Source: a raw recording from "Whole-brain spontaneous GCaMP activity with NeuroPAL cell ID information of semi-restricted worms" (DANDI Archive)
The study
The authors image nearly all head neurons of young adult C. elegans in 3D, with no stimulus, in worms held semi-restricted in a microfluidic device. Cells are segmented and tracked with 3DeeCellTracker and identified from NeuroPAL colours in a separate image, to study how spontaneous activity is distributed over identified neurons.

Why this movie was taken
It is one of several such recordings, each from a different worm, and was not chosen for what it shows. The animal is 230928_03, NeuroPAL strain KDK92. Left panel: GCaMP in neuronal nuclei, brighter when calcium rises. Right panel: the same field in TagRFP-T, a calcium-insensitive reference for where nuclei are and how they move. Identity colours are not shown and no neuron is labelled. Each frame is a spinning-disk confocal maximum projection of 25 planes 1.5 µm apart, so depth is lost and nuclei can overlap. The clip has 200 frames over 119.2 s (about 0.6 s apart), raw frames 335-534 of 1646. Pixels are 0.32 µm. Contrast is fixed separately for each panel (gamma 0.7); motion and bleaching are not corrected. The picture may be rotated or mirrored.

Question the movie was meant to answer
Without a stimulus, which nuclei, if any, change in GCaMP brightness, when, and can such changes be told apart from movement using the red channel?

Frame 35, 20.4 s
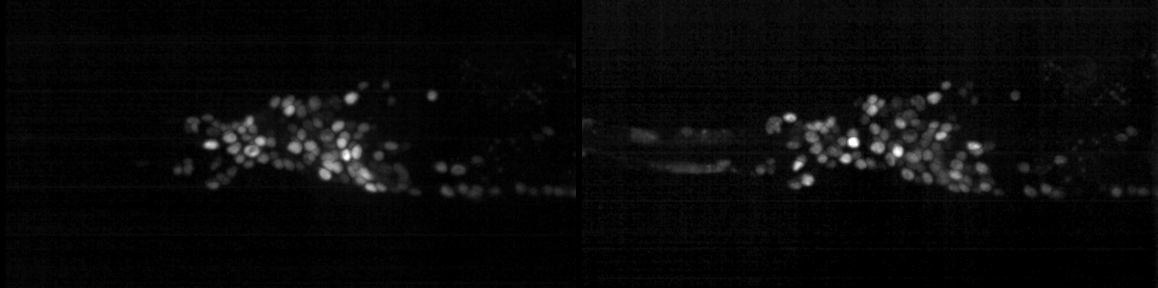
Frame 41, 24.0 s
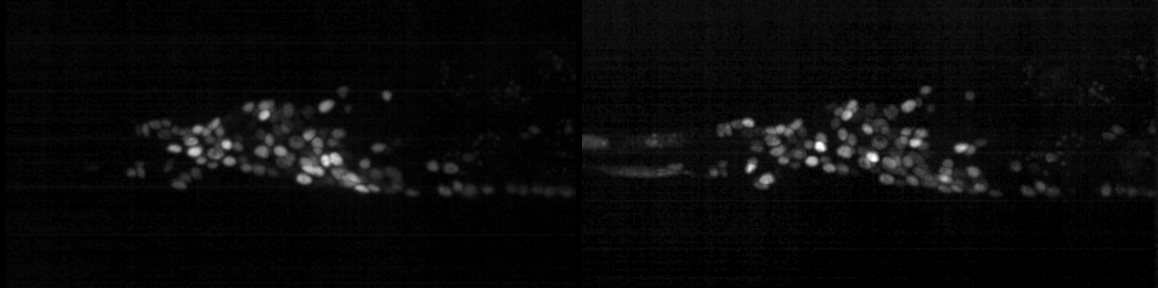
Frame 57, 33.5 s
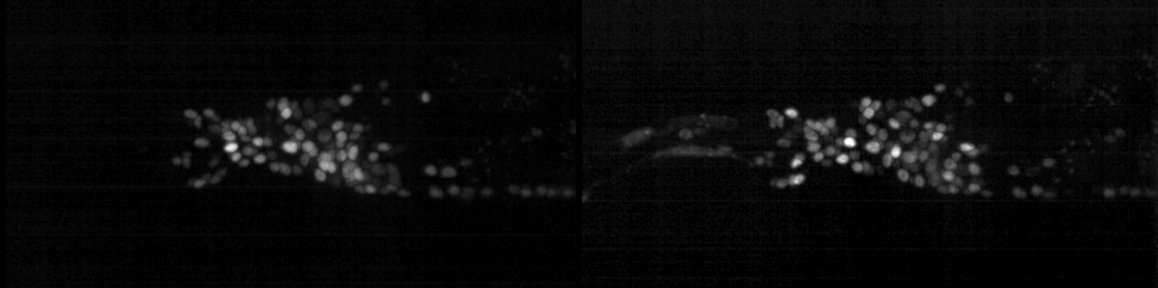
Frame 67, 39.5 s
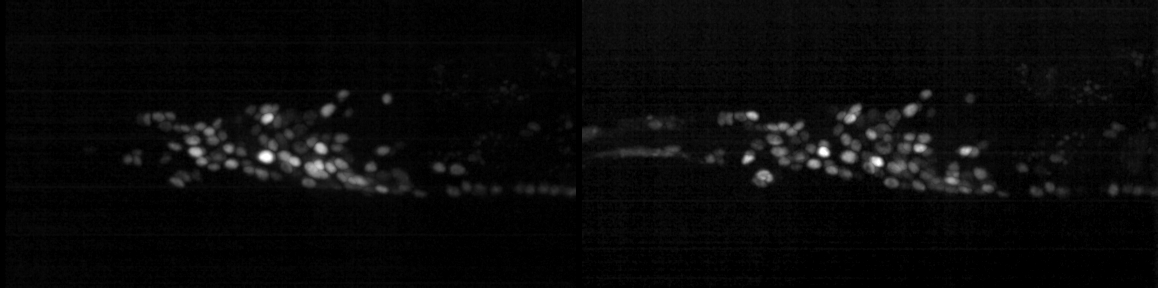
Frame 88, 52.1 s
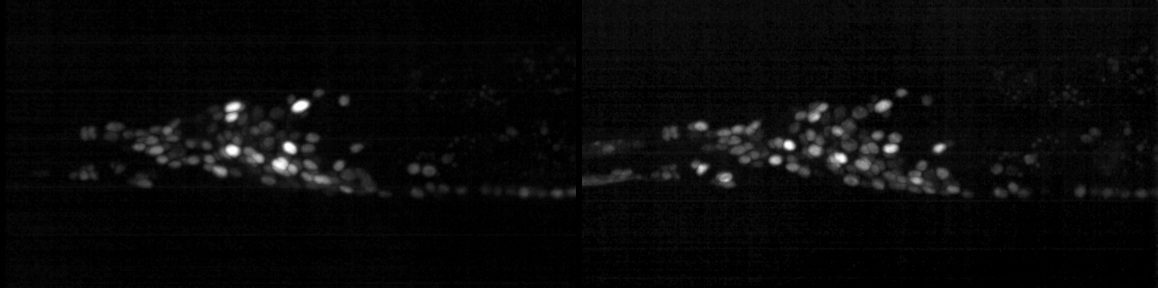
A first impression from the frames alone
The same multi-neuron switch replays about 78 s apart, led each time by a ventral-edge neuron. Seen: the ventral-edge neuron is half up at about 11.5 s and again at about 90-92 s. Each time the central and dorsal rear neurons then fall to half about 3-5 s later, mid-rear and ventral-half neurons rise, and the anterior cluster neuron is half up 9-12 s after the first step. TagRFP-T shows no matching changes. Known: immobilized worms alternate between opposing command states. Inference: this is one stereotyped transition, and the ventral-edge cell marks or helps cause the end of the central/dorsal rear state. A leader that starts while the old state is still high is unexpected if the two groups simply exclude each other.

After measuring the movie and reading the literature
A worm's brain switch replays, without one leader
In one resting worm, dozens of head neurons went through a similar hand-over of activity twice, 78 seconds apart; a neuron on the belly-side edge switched on early both times, but others changed with it the first time and clearly before it the second time, so it is not shown to lead or cause the switch.

The claim needs cell names, many switches and perturbation. None could be tested here: the clip is 200 of 1646 frames of one worm and holds two switches of this kind.

An unstimulated worm's head neurons divide into opposing groups that take turns. I followed the nuclei in red and read green at the same places. The replay is real. As a state-A group fades, a state-B group comes on. The pattern of 75 ROIs at the first switch recurs only at a shift of 77.9 s (r = 0.72, maximum elsewhere 0.24). The ventral-edge nucleus brightens 9- to 11-fold at 2 of 2 switches, half up at 11.1 and 90.4 s; the anterior cell follows 11.6 and 9.7 s later.

The word 'led' does not hold. Of 13 cells compared, one starts clearly before the edge cell in switch 1 and two tie with it; in switch 2, three are clearly earlier and one ties. In fairness to the first reader, the edge cell starts before 10 and 9 of the 13, and the only cell clearly earlier both times (48) does not repeat cleanly.

The display clips the central and dorsal cells before they fall. From unclipped pixels, the edge cell still starts about 4 s before the central cells (2.4-4.1 s by another fit), but only 0-1.3 s before the dorsal cell in switch 2. Slow indicator decay inflates half-fall lags. The overlap survives: unclipped neighbour 49 is near plateau when the edge cell is past half.

Could projection or excerpting have made it? Maximum projection can merge nuclei, and red in the edge ROI varies 1.5- to 1.6-fold, too little for the green change; a larger retraction at about 57-66 s gives no rise. A small blip at about 117 s does coincide with retraction. The excerpt limits the count: two switches cannot show a rule, a period or a cause.

In the two other worms whose order I measured (three switches), a ventral-edge leader was seen in 0 of 2, although one had early ventral-half cells. Homology is unknown and that worm's most edge-like cells were badly tracked. Two movies failed tracking; one was not timed.

The record lists no publication. Nearest in print, stereotypy within but not between animals is known, as are excitation of the next motor module while the old is active and ordered sequences with cells that end reversals. A cell starting during the old state is therefore expected. What remains new is one unidentified pulse cell in one worm.

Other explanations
The rivals are not mutually exclusive, so the figures need not sum to 1.

1. The ventral-edge cell causes or triggers the end of state A. Needed tests (perturbation, many switches) could not be run. FOR: it starts 2.4-4.6 s before 43 and 49 in 2 of 2 switches. AGAINST: other cells tie with or precede it; lag to 65 is 0-1.3 s in switch 2; the lead was absent in 2 of 2 measured worms. About 7%.

2. Motion, focus or projection overlap. FOR: the head is pulled back before or around both switches; red rises 1.3- to 1.7-fold in 75, 51 and 48; the 117-s blip coincides with retraction. AGAINST: edge green changes 9- to 11-fold, raw crops show the nucleus brightening in place, and a larger retraction at about 57-66 s gives no rise. Under 3% for the main effect; the small early rises of 48 and 51 are less secure.

3. Overlap of edge cell and state A produced by clipping and slow decay. FOR: 43 and 65 clip; decay tau about 4-8 s. AGAINST: unclipped 49 reaches a 20% fall only at 13.2 and 93.0 s, when the edge cell is past half (11.1, 90.4 s). Deconvolved firing was not computed, so about 15% as the full account.

4. Proprioceptive trigger by head retraction. FOR: retraction at about 7-10 and 81-86 s precedes the rise. AGAINST: the retraction at about 57 s gives none. About 10% as a contributor.

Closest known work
Nearest opened: PMC6624016 (passages), a reanalysis of whole-brain recordings of five immobilized worms (Kato et al. 2015). Activity runs in loops; reversal onset can be decoded within each animal, decoding fails across animals, and commands are predicted up to 30 s ahead. Same: replay within a worm, differences between worms. Differs: identified neurons and many cycles. Left as new here: only one more worm with a replay, and an unidentified ventral-edge pulse cell not isolated in the passages read.

PMC7338056 (passages): reversal neurons AIB excite turning neuron RIV electrically; RIV rises just before the turn, and feedback inhibition from the turning module helps end the reversal. Same: a next-module cell starting while the old state is active, which answers the reader's 'unexpected' point. Differs: identified cells, perturbation, moving worms.

PMC11326294, published as PMC13246447 (preprint passages; published version not opened): stereotyped sequence at each reorientation; SAA, active during reversals, promotes their end. Differs: identity, behaviour, silencing.

PMC13661047 (passages): AVA, RME, SMDD and SMDV clusters in a chip. Differs: stimulus-driven.

PMC6736843 (abstract only): RIS as a locomotion-stop neuron; no identity claim is made here.

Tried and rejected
- Automatic half-times over wide windows mislabelled some multi-peaked cells (48, 27, 38, 42); judged from traces instead.
- First registration drifted up to about 26 px at the rear for frames about 55-95, giving false changes in ROIs 76, 78, 82 and 90; caught by red jumps and redone.
- Fall onsets from clipped cores of 43 and 65 rejected in favour of unclipped rim pixels and neighbour 49.
- Background processing was lost, so four other movies were registered at every second frame; two failed and are not counted.
- Tried to decide from head position whether state A is forward or reversal; retractions occur within state A and at both kinds of switch, so undecided.
- My earlier wording that several cells change before the edge cell both times was withdrawn: in switch 1 only ROI 48 is clearly earlier, the others tie. My earlier wording that it rises nowhere else was withdrawn because of the blip at about 117 s.

